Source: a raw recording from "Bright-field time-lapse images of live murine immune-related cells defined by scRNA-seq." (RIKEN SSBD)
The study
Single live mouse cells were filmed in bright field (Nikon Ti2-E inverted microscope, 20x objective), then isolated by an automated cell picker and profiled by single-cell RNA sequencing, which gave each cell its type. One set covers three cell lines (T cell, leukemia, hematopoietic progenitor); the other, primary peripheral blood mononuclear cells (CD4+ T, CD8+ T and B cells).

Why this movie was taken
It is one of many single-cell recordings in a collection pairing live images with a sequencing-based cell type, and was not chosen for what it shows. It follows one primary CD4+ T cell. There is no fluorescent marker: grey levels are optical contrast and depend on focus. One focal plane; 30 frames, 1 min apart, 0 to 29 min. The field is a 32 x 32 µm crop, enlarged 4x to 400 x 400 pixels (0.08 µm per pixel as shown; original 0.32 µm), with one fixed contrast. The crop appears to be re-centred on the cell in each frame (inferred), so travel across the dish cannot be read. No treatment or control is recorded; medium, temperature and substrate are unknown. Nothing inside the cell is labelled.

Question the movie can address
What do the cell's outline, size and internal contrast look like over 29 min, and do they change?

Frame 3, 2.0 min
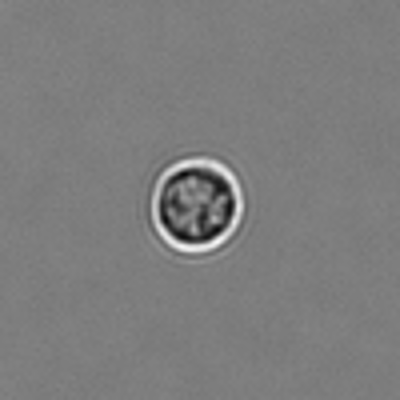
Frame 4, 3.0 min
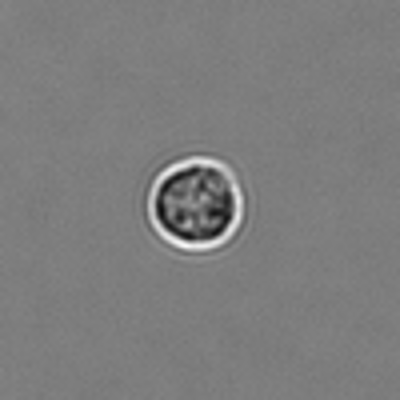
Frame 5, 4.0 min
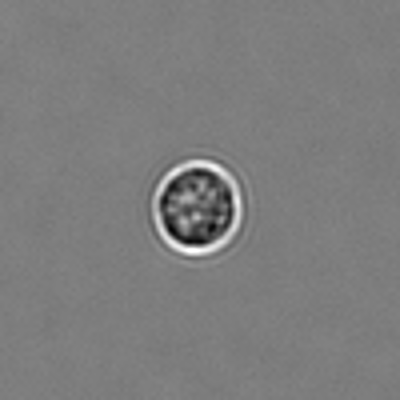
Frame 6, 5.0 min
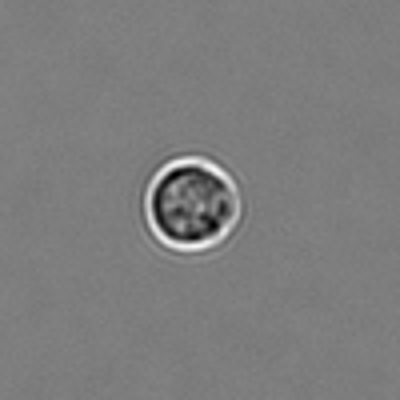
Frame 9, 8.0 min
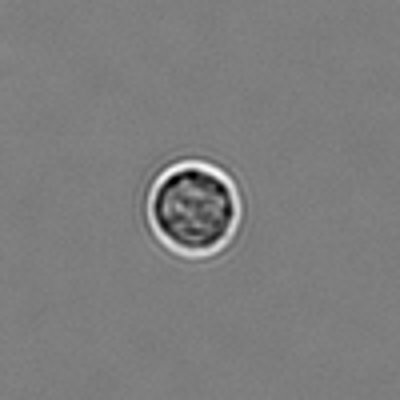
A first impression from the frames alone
Bulges, kinks and weak-edged arcs keep returning to the same half of a cell that is supposed to be turning. The notes treat each asymmetry separately, but across the contact sheets their positions look biased. The bulges or bowed arcs at 3, 5, 17, 19, 27 and 29 min, and the corners or dents at 10, 12, 13, 14, 16, 20 and 26 min, lie mainly on one half of the margin, spread over a wide arc. The opposite margin is usually smooth, with a continuous dense rim. Exceptions are straightened flanks on or near the smooth half at 3, 21, 22 and 27 min, and the kink at 21 min, which lies near the boundary between the halves. A cell that reoriented freely should show a lasting irregularity at all positions over 29 min. The bias therefore suggests either that the cell keeps a rough orientation, with one cortical sector more deformable or lying over a cytoplasmic pocket (a weak hidden polarity without a uropod), or that a local contact or slow flow acts from one side. This is inference. The edge is also fainter on one side from the start, so tilted illumination could make irregularities easier to see there.

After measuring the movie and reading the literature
T cell outline irregularities lean weakly to one side
In one round CD4+ T cell, small bumps and dents lay somewhat more often on the right and upper right, but the lean was marginal on the bright rim, had gone from that rim in the last ten minutes, and was not significant in three comparable cells, so it does not show a hidden front and back.

A resting blood T cell should be nearly round, with small fluctuations of its edge. The first reader thought bumps and dents kept returning to one half of this cell and offered hidden polarity, an outside influence or tilted light.

What would be needed to name a cause is missing: beads, illumination calibration, faster frames and cortical labels. What can be tested is the lean itself.

The shapes are visible but small: outline SD is 40-104 nm in a 3.4 um rim radius. In this one cell, 22 of 30 frames lean to a half centred on the upper right, a half chosen after seeing the data. The largest departures at 3, 5, 10, 12, 13, 16 and 17 min fit; those at 19 and 27 min are at the bottom. The bright-rim contour gives only marginal clustering (R=0.117, p=0.044; 0.072 without the 5 min frame), with none in the last third. The inner edge is clearer (R=0.171, p=0.0006).

Could the imaging or averaging have made this? The inner dark rim is faintest on the right, and a small simulation with no bulges gave false inner-edge clustering. I first took that as an artefact. A larger test went the other way: 600 synthetic cells with this movie's static rim, its own outlines turned at random and randomly turned texture gave almost no bias (R=0.007 rim, 0.032 inner edge). Against them the rim lean has p=0.058 and the inner-edge lean p=0.004. Static edge visibility therefore does not explain it; frame-to-frame changes in rim contrast, largest on the right, were not modelled. Fourfold enlargement of 0.32 um pixels puts all departures below one source pixel. Re-centring removes position, and so hides any travel or flow, but should not by itself favour one side (inference).

Three fully traced control cells show no significant lean, two of them on the same plate; a fourth, in 12 frames, leans elsewhere on the rim. The fifth could not be traced.

Orientation-holding was not shown: neither interior texture nor outline matches itself after one minute. By inference, a free sphere this size would turn by diffusion within one to two minutes. Moving organelles could give the same result.

No paper comes with the record, and searches found none. The nearest result I opened is that chemokine-treated T cells open their cortex preferentially near the centrosome; here the cell is resting and unlabelled.

I conclude that this one cell has a weak lean, clearest at its inner edge. Chance plus frame selection is the leading account, short of even odds; a softer sector, local influence or changing optics remain open.

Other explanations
1. Time-varying or cell-specific optics (tilt, focus, a rim patch that fades in some frames), not modelled by the static-rim simulation (about 20%). FOR: inner-edge slope is weakest on the right (25.2 against 34.3 upper left) and its temporal SD is largest there (7.35 against 4.57); the tracer spikes inward at the faint 5 min bulge; dark-rim dipole direction drifts. AGAINST: the rim contour leans the same way; weighting by slope keeps p=0.017, though the direction moves to 88 deg; static-rim bias is negligible. A real thin bulge would also lower the edge contrast.
2. Cell-intrinsic softer sector or cytoplasmic pocket in a roughly held orientation (about 20%). FOR: inner-edge lean, dents as well as bulges. AGAINST: residual interior texture has no fixed-orientation match after 1 min (0.024; null SD 0.164) and outlines are uncorrelated. Moving organelles could also erase the match, so holding is untested; best-rotation matches (0.357 against null 0.308) are too weak to measure turning.
3. Local contact or slow one-sided flow (about 15%). FOR: it would fix direction in the image despite turning. AGAINST: two same-plate cells show no significant lean; no neighbour is visible in the crop. Re-centring hides travel and well positions are unknown.
A single plate-wide tilt as sole cause is disfavoured: p4_27 has a similar rim-peak pattern without clustering.

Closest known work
Nearest opened: PMC12457651 (passages): in human CEM T cells the opening of the cortical actin cage after chemokine tends to be near the centrosome (mean angle 59.7, median 37.5 deg); resting blood T cells are already very round (0.90). Same: a preferred cortical site in T cells. Differs: chemokine-stimulated, adherent, labelled. Left as new: only a weak, unlabelled lean of sub-pixel outline irregularities in 1 resting cell.
PMC10562802 (passages opened): naive human CD4+ T cells in bright field; unresponsive rounded cells show no motion beyond Brownian diffusion. Differs: no angular analysis of small irregularities in the passages read.
PMC7028084 (passages opened): Arp3-depleted mouse CD8+ effector T cells bleb at the leading edge. Differs: perturbed, migrating.
PMC5532237 (search abstract only): bleb sites predicted from cell geometry in Dictyostelium. Differs: organism and confinement.
PMC4328143 (search abstract only): stable-bleb polarity in zebrafish progenitors. Differs: strong, invariant polarity.

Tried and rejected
A check gave no output. A simple radial-peak tracer failed on p4_31; its significant p4_31 results are discarded and a closed-path tracer used instead. Inner contours of p8_80 and p6_58 contain spikes; the unfiltered versions are unusable. Weighting by rim brightness raised significance here (p=0.003) but also created clustering in both control cells tested, so it is rejected. Interior texture could not measure rotation. The small simulation of a check (2 runs per case; one random-direction run gave a false inner-edge p=0.045) is superseded for optical bias by a check. My earlier verdict of 'artefact' is withdrawn because of a check. Limits of a check: the rim template is static and averaged, interior texture is damped near the edge, and the synthetic inner-edge rms (40.9 nm) is slightly below the real one (44.5).

